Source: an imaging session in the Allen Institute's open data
# A visual cortex that is busiest when the stripes stop

In this mouse, the most effective part of a monotonous stream of moving stripes was the gap. When the screen stayed grey for one second instead of the usual third of a second, between a third and a half of the neurons recorded in primary visual cortex became more active, and the population's inferred firing reached about three times its level during the stripes themselves.

That looks like a cortex announcing that something is missing. Much of the evidence points to a simpler account: fast, full-screen motion holds many cells down, and they rebound when it ends. They begin to rise before anything is overdue, and they also rise when the stripes merely slow down. History seems to matter too, because the rebound was twice as large in a dense, steady stream as in a later, sparser and irregular one. The resting animal also showed something unexpected. Several times a minute, primary visual cortex fell almost silent for over half a second while the neighbouring visual area only dipped.

## The circuit and the experiment

Primary visual cortex (V1) is the main cortical target of the visual thalamus. The lateromedial area (LM) lies beside it, receives its output and sends feedback. Theories of predictive processing propose that such circuits learn regularities and signal departures from them. But neurons also adapt, inhibit each other and recover, and these ordinary processes can make a pause look like a surprise.

A four-month-old male mouse, head-fixed on a running disc, watched a screen for 73 minutes with no task. Its neurons carried the calcium indicator jGCaMP8s, concentrated in cell bodies and expressed without regard to excitatory or inhibitory type. Two-photon imaging followed 1,285 cells in V1 and 899 in LM, about 9.5 times a second. Each area was sampled at four depths between roughly 60 and 440 µm, spanning approximately the top of layer 2/3 to upper layer 5. The mouse ran only 6% of the time, so this is mostly a portrait of cortex at rest.

In the main block, one full-screen drifting grating, the standard, appeared 2,239 times over 27 minutes. It lasted 367 ms and was normally followed by 334 ms of grey. Occasionally the gap was 133 ms, 484 ms or one second, or a grating was left out. The last two cases both produce about a second of grey, here called a long blank.

Before and after this block, the mouse saw 14 directions of motion mixed at the same beat. Later it saw mixed gratings without gaps, the standard at irregular intervals, stripes drifting continuously at varying speed, a film of moving patterns and small patches for mapping receptive fields.

Below, "calcium signal" means the fractional change in fluorescence (ΔF/F), and "activity" means firing as inferred from it, a measure that misses weak firing and so tends to enlarge ratios. All measurements come from this one session.

## Up to half of V1 rises in a long blank

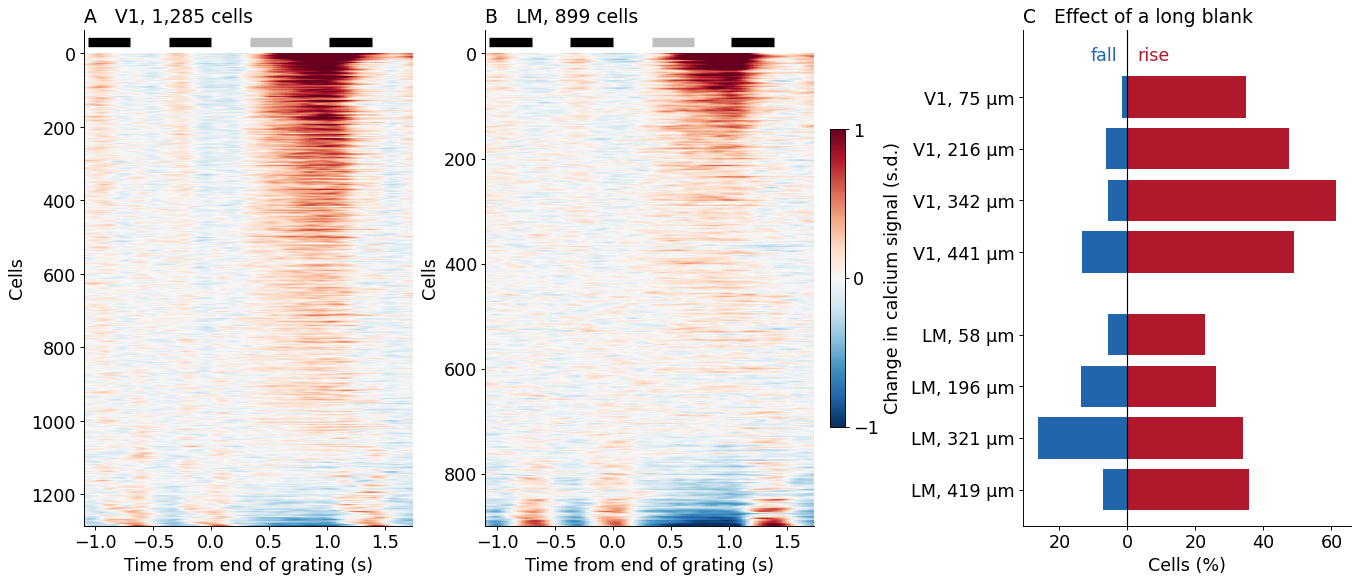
*Each row in A and B is a cell, ordered on half of the long blanks and shown on the other half. Black bars mark gratings, and the grey bar marks the one that failed to come on time.*

Across 68 long blanks, 52% of V1 cells and 29% of LM cells rose significantly above their level in the preceding cycles. Call these 935 neurons blank cells. Only 7% of V1 cells and 14% of LM cells fell, and as a group those were cells that the standard drove. Ordinary cycles put to the same test yielded under 1% of either kind.

Averaged over all cells, activity in the blank was 2.9 times that during the standard in V1, and 1.7 times in LM. The effect was most widespread in V1 at 342 µm, around the thalamic input layer, where signals were also strongest: 61% of cells rose and 6% fell. LM at a similar depth was split into two opposed camps, with 34% rising and 26% falling.

Some of this breadth comes from background light, both from the surrounding mesh of axons and dendrites and from the screen, whose grey appears to have been slightly brighter than its stripes. With the background subtracted in full, 31% of V1 cells and 20% of LM cells still rose. No cell appeared to be counted in two planes, and the mouse was still for 65 of the 68 blanks.

Blank cells were both suppressed and then released. During the standard, their activity was 59% of its level on a nearly empty grey screen late in the session. In the blank it overshot that level about threefold.

Other work has shown that VIP interneurons, a small inhibitory class, favour weak contrast and are suppressed by strong gratings (Millman and colleagues, eLife, 2020). The blank cells here are too numerous to be only those. Inhibitory neurons make up at most about a fifth of cortical neurons, so many blank cells are very likely excitatory. The probable mechanism is broad inhibition recruited by the large grating, followed by a rebound when it lifts.

## The climb is timed from the last grating

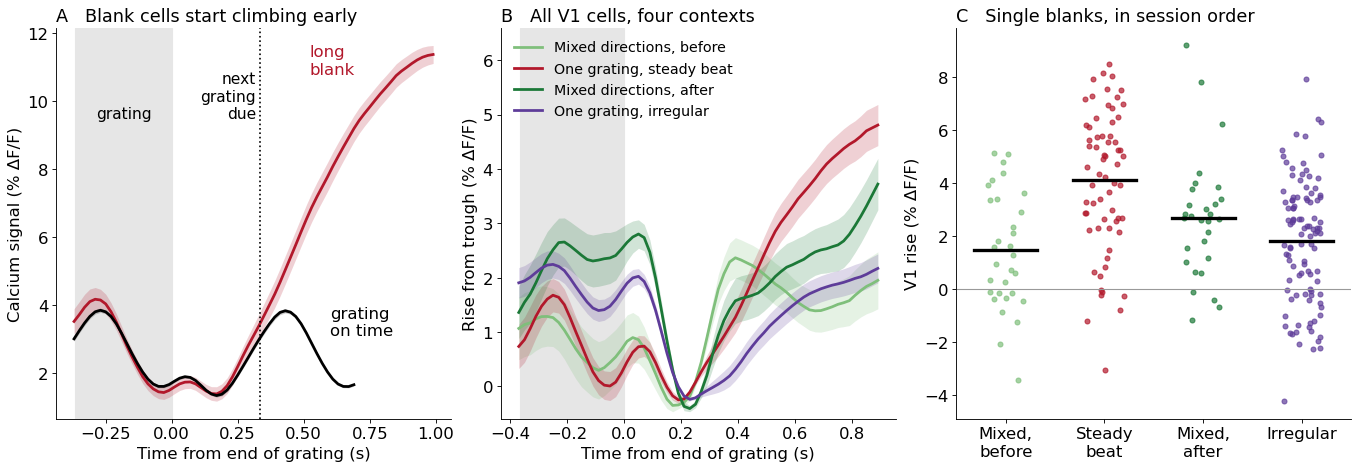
*A: blank cells in ordinary cycles and in long blanks. B and C: all V1 cells during long blanks in four contexts, with the mouse still. Bands are standard errors and black bars are means.*

Blank cells did not wait to find out that a grating was missing. Their signal turned upward about 180 ms after each grating ended, some 150 ms before the next was due. On ordinary cycles the next grating cut the climb short. In a long blank it carried on through the due time with no obvious kink, and was flattening by one second.

The climb followed the stimulus when the stimulus left the beat. After a grating that came 200 ms early or 150 ms late, the upturn came about 160 ms after that grating's end, almost the usual delay. A clock holding the old rhythm would have shifted it by far more.

The two camps traded places quickly when a grating arrived. Grating-driven cells began to rise after about 75 ms in V1 and about 100 ms in LM. Blank cells turned downward within about 150 ms.

Individual blank cells climbed at their own pace. Among the 130 most reliable, the middle 80% reached half height between 0.44 and 0.68 s into the blank. Their order was partly preserved from the first half of the block to the second (rank correlation 0.55), with no clear progression across depth. On held-out blanks, one snapshot of the population gave the elapsed time with a median error of 79 ms, against 166 ms for guessing. The averages of the two camps alone did nearly as well, at 94 ms.

The circuit therefore carries a rough measure of time since the last stimulus, which needs little more than one group recovering while another fades. This agrees with electrical recordings in which visual cortical firing ramps straight through an omitted image (Science Advances, 2025, PMC12094227).

## The rebound is largest in a dense stream of one grating

If recovery from the last grating were everything, the same grating followed by the same stretch of grey would always give the same climb. It did not. With the mouse still, the V1 calcium signal rose by 4.1% in the steady main block and by 1.8% in the irregular block, which began 11 minutes after it ended. LM showed a similar ratio, 2.4 against V1's 2.3.

The V1 ratio was still 2.0 for just the last nine minutes of the steady block, which argues against slow drift, though not against a change of state between blocks. It was 2.2 with the background fully subtracted, and 1.9 without the episodes of silence described below.

Early gratings gave a weak hint of sensitivity to rhythm. In the steady block, a grating arriving after only 133 ms evoked roughly 10 to 30% more LM activity than an on-time one, depending on how firing is inferred, and V1 showed a similar but less certain gain. In the irregular block, LM responded about equally after short and normal gaps. This rests on 30 early gratings, and the difference between blocks was borderline.

Three observations caution against calling these prediction errors. First, the beat alone was not enough. With mixed directions at the same beat, the V1 rise was only 1.5% before the main block and 2.7% after it, although it started promptly.

Second, the rebound did not grow over the steady block. It averaged 4.5% in the first half and 3.7% in the second, and the second blank, 38 seconds in, already gave a large one.

Third, the steady block packed gratings more densely, 83 a minute against 50. Within the irregular block, denser recent stimulation was followed by a somewhat larger rebound (correlation about 0.2). Extending that trend accounts for roughly 40 to 70% of the difference between blocks, with enough uncertainty to account for all of it. A recent imaging study that alternated regular and irregular audiovisual streams at the same average rate found nearly identical responses to odd intervals in both (Science Advances, 2026, PMC13496207).

Context seems to matter here, but regularity need not be the reason. My guess is that rapid repetition of one pattern builds up a suppression whose removal produces a larger overshoot. A true expectation of timing remains possible.

## Blank cells also respond when the stripes slow down

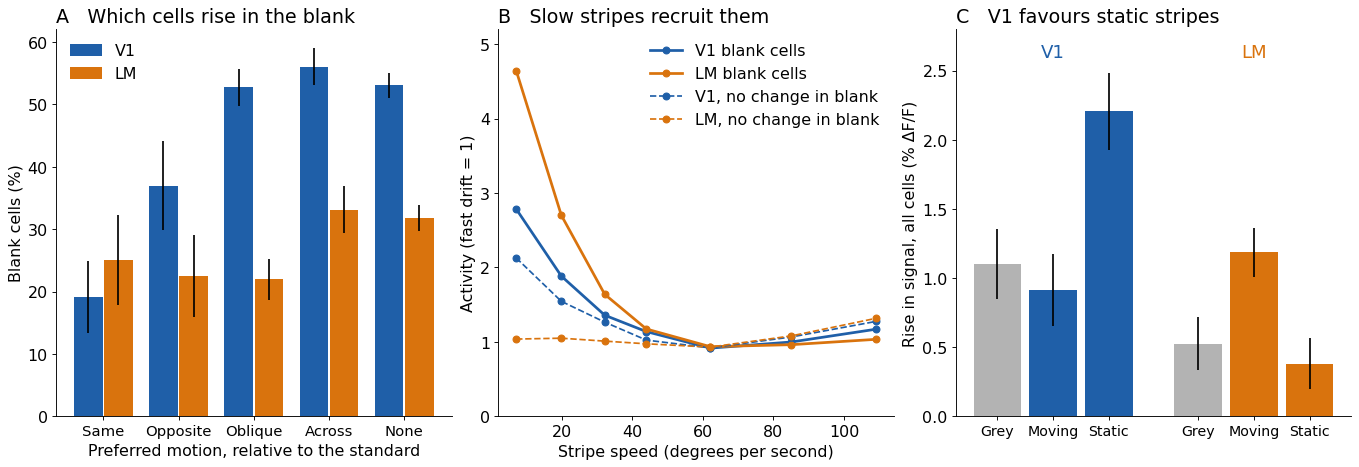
*A: the share of blank cells, grouped by direction preference measured before the main block. "Across" means stripes within 22.5° of perpendicular to the standard, and "None" means untuned. B: activity under continuously visible stripes. C: the mixed blocks, where "Grey" means that the grating was left out. Error bars are standard errors.*

Blank cells were ordinary visual neurons in other settings. Some 86% responded repeatably to the film, and 47% were tuned for direction, against 49% of all cells.

In V1, cells preferring the standard seldom rebounded. Only 19% of them were blank cells, compared with 56% of those preferring roughly perpendicular stripes and 53% of untuned cells. LM showed no reliable difference of this kind.

Cells preferring the opposite direction were not favoured: 37% in V1 and 23% in LM were blank cells. A neural version of the waterfall illusion, in which prolonged motion leaves an aftereffect in the reverse direction, would have put them first. The V1 pattern better fits broad inhibition, which dominates in cells that get little excitation from the standard.

A separate test came more than 17 minutes after the main block, when stripes stayed on the screen and drifted at varying speed. When they slowed below about 12 degrees per second, a quarter of the standard's speed, blank cells became active. Those in LM reached 4.6 times their activity during fast drift, and those in V1 reached 2.8 times. These slowdowns were few, about 16 episodes totalling six seconds, but both effects exceeded every time-shifted comparison.

In LM the rise was selective, since cells indifferent to the blank stayed at their usual level. In V1 it was general, and even those cells reached 2.1 times.

Neither a grey screen nor a broken beat is therefore needed to recruit blank cells. Slowing is enough, whether it releases them from inhibition or excites them directly. This fits earlier work showing that V1 responses to a sudden halt in visual flow can arise from ordinary preferences for slow motion (Muzzu and Saleem, Cell Reports, 2021).

## This patch of V1 favours static stripes, unlike LM

The mixed blocks included a motionless version of the standard, and the two areas treated it differently. In V1 the mean calcium signal rose by 2.2% with static stripes and 0.9% with moving ones. It rose by 1.1% when no grating came at all, so the moving standard gave this population no net drive. In LM the rises were 0.4% for static stripes, 1.2% for moving ones and 0.5% for grey.

Among V1 cells that distinguished the two gratings, 219 preferred static and 76 preferred moving. LM was nearly balanced, at 69 and 82. The V1 majority held in both mixed blocks and after full background subtraction, which left LM's lean towards motion uncertain. The reversal between areas recurred in the block of gratings shown without gaps.

This may explain why the blank dominates V1 more than LM. At 50 degrees per second, the standard is probably too fast for much of this V1 population, so it supplies more inhibition than excitation. Static gratings were rare, however, and novelty could add to their effect. The two fields also viewed places roughly 30 degrees apart, so the contrast need not hold for the areas as a whole.

## Repetition weakens responses but leaves preferences intact

The 53 cells that clearly preferred the standard adapted quickly. Over the first 50 repeats their activity was about 55% of what the same grating had evoked among mixed directions. It fell to 31% over the next 200 repeats and was still 28% in the last 500. Nearly all the loss occurred within three minutes.

When mixed directions returned, their activity recovered only to about 75% of its original level (87% by calcium signal). Cells preferring other orientations kept about 95% by either measure.

Preferences barely moved. Among 712 well-tuned cells, 83% kept their preferred orientation to within 22.5° across the main block. Agreement between separate trials within the first block was 87%, and chance was 38%. Thousands of repeats thus turned down the response, probably through synaptic depression and inhibition, while leaving the circuit's selectivity much as it was.

## At rest, V1 falls nearly silent while LM only dips

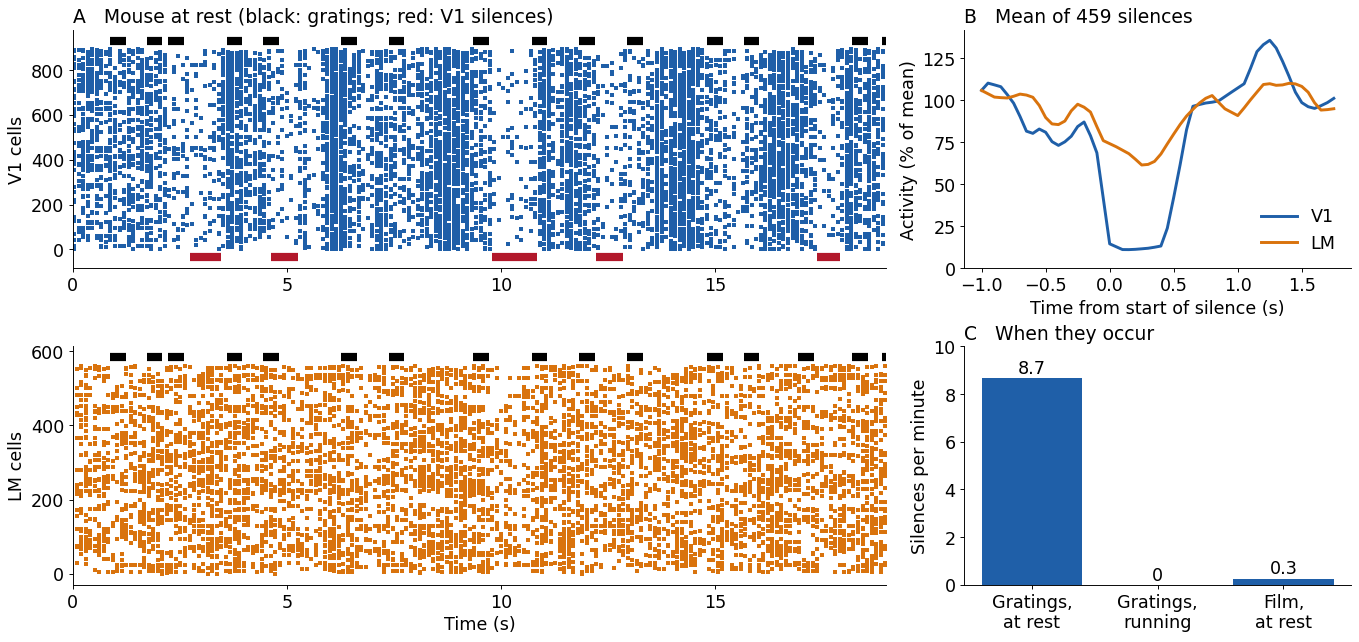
*A: nineteen seconds of the irregular block that were rich in silences, showing the two middle depths of each area. Each dot is an inferred firing event. B: activity around the start of V1 silences. C: their rate in three conditions.*

The averages conceal continual swings in V1, the deepest of which were near-silences. On 459 occasions, the pooled activity of 895 V1 cells at the two middle depths stayed below 30% of its mean for at least half a second. These silences typically lasted 0.6 s, and the longest lasted 1.5 s. Activity within them averaged 13% of normal. The shallowest and deepest V1 planes fell at the same moments, to 31% and 44%.

LM dipped only to 70%, and met the same definition of silence twice. With equal numbers of equally weighted cells from all depths, the counts were 251 in V1 and 14 in LM.

The silences were collective events. They appeared in 171 of 1,662 ordinary stimulus cycles, and in none when each cell's cycles were shuffled independently. They are unlikely to be movement of the brain, since they came with the wheel quiet and largely spared LM, which was imaged at the same time.

Flashed gratings shaped their timing. In the irregular block, 26 of 33 began within 250 ms after a grating ended, a window covering only 21% of the time. In the steady block, most began during a grating. Flashes were not required, however, since silences also came 6.5 times a minute under continuously drifting stripes.

They also depended on the animal's state and on what it saw. During flashed gratings they occurred 8.7 times a minute at rest. None occurred in 156 seconds of running, where the resting rate predicts about 23. During the film, even at rest, the rate was only 0.3 a minute.

Voltage imaging has shown that mouse V1 produces bouts of roughly 5 Hz oscillation, with strong hyperpolarising phases, that typically last 0.5 to 0.7 s (Communications Biology, 2026, PMC12894671). Such rhythms have been linked to the loop between cortex and thalamus. The silences may be their calcium signature, but this is a guess, because the imaging was too slow to resolve the rhythm. LM's persistence suggests that it can be sustained briefly by other inputs, perhaps from higher-order thalamus or from parts of V1 outside the imaged field.

## What this circuit seems to do

In this resting mouse, a repeated moving pattern kept a small group of neurons active and held a much larger group down. When the motion ended or slowed, the larger group took over, with a time course that reflected how long ago the stimulus had stopped and a size that varied with what had come before. Such a circuit makes interruptions conspicuous whether or not it predicts them. Alternating regular and irregular streams, matched for the number of gratings per minute, would show whether it also knows when the next one is due.

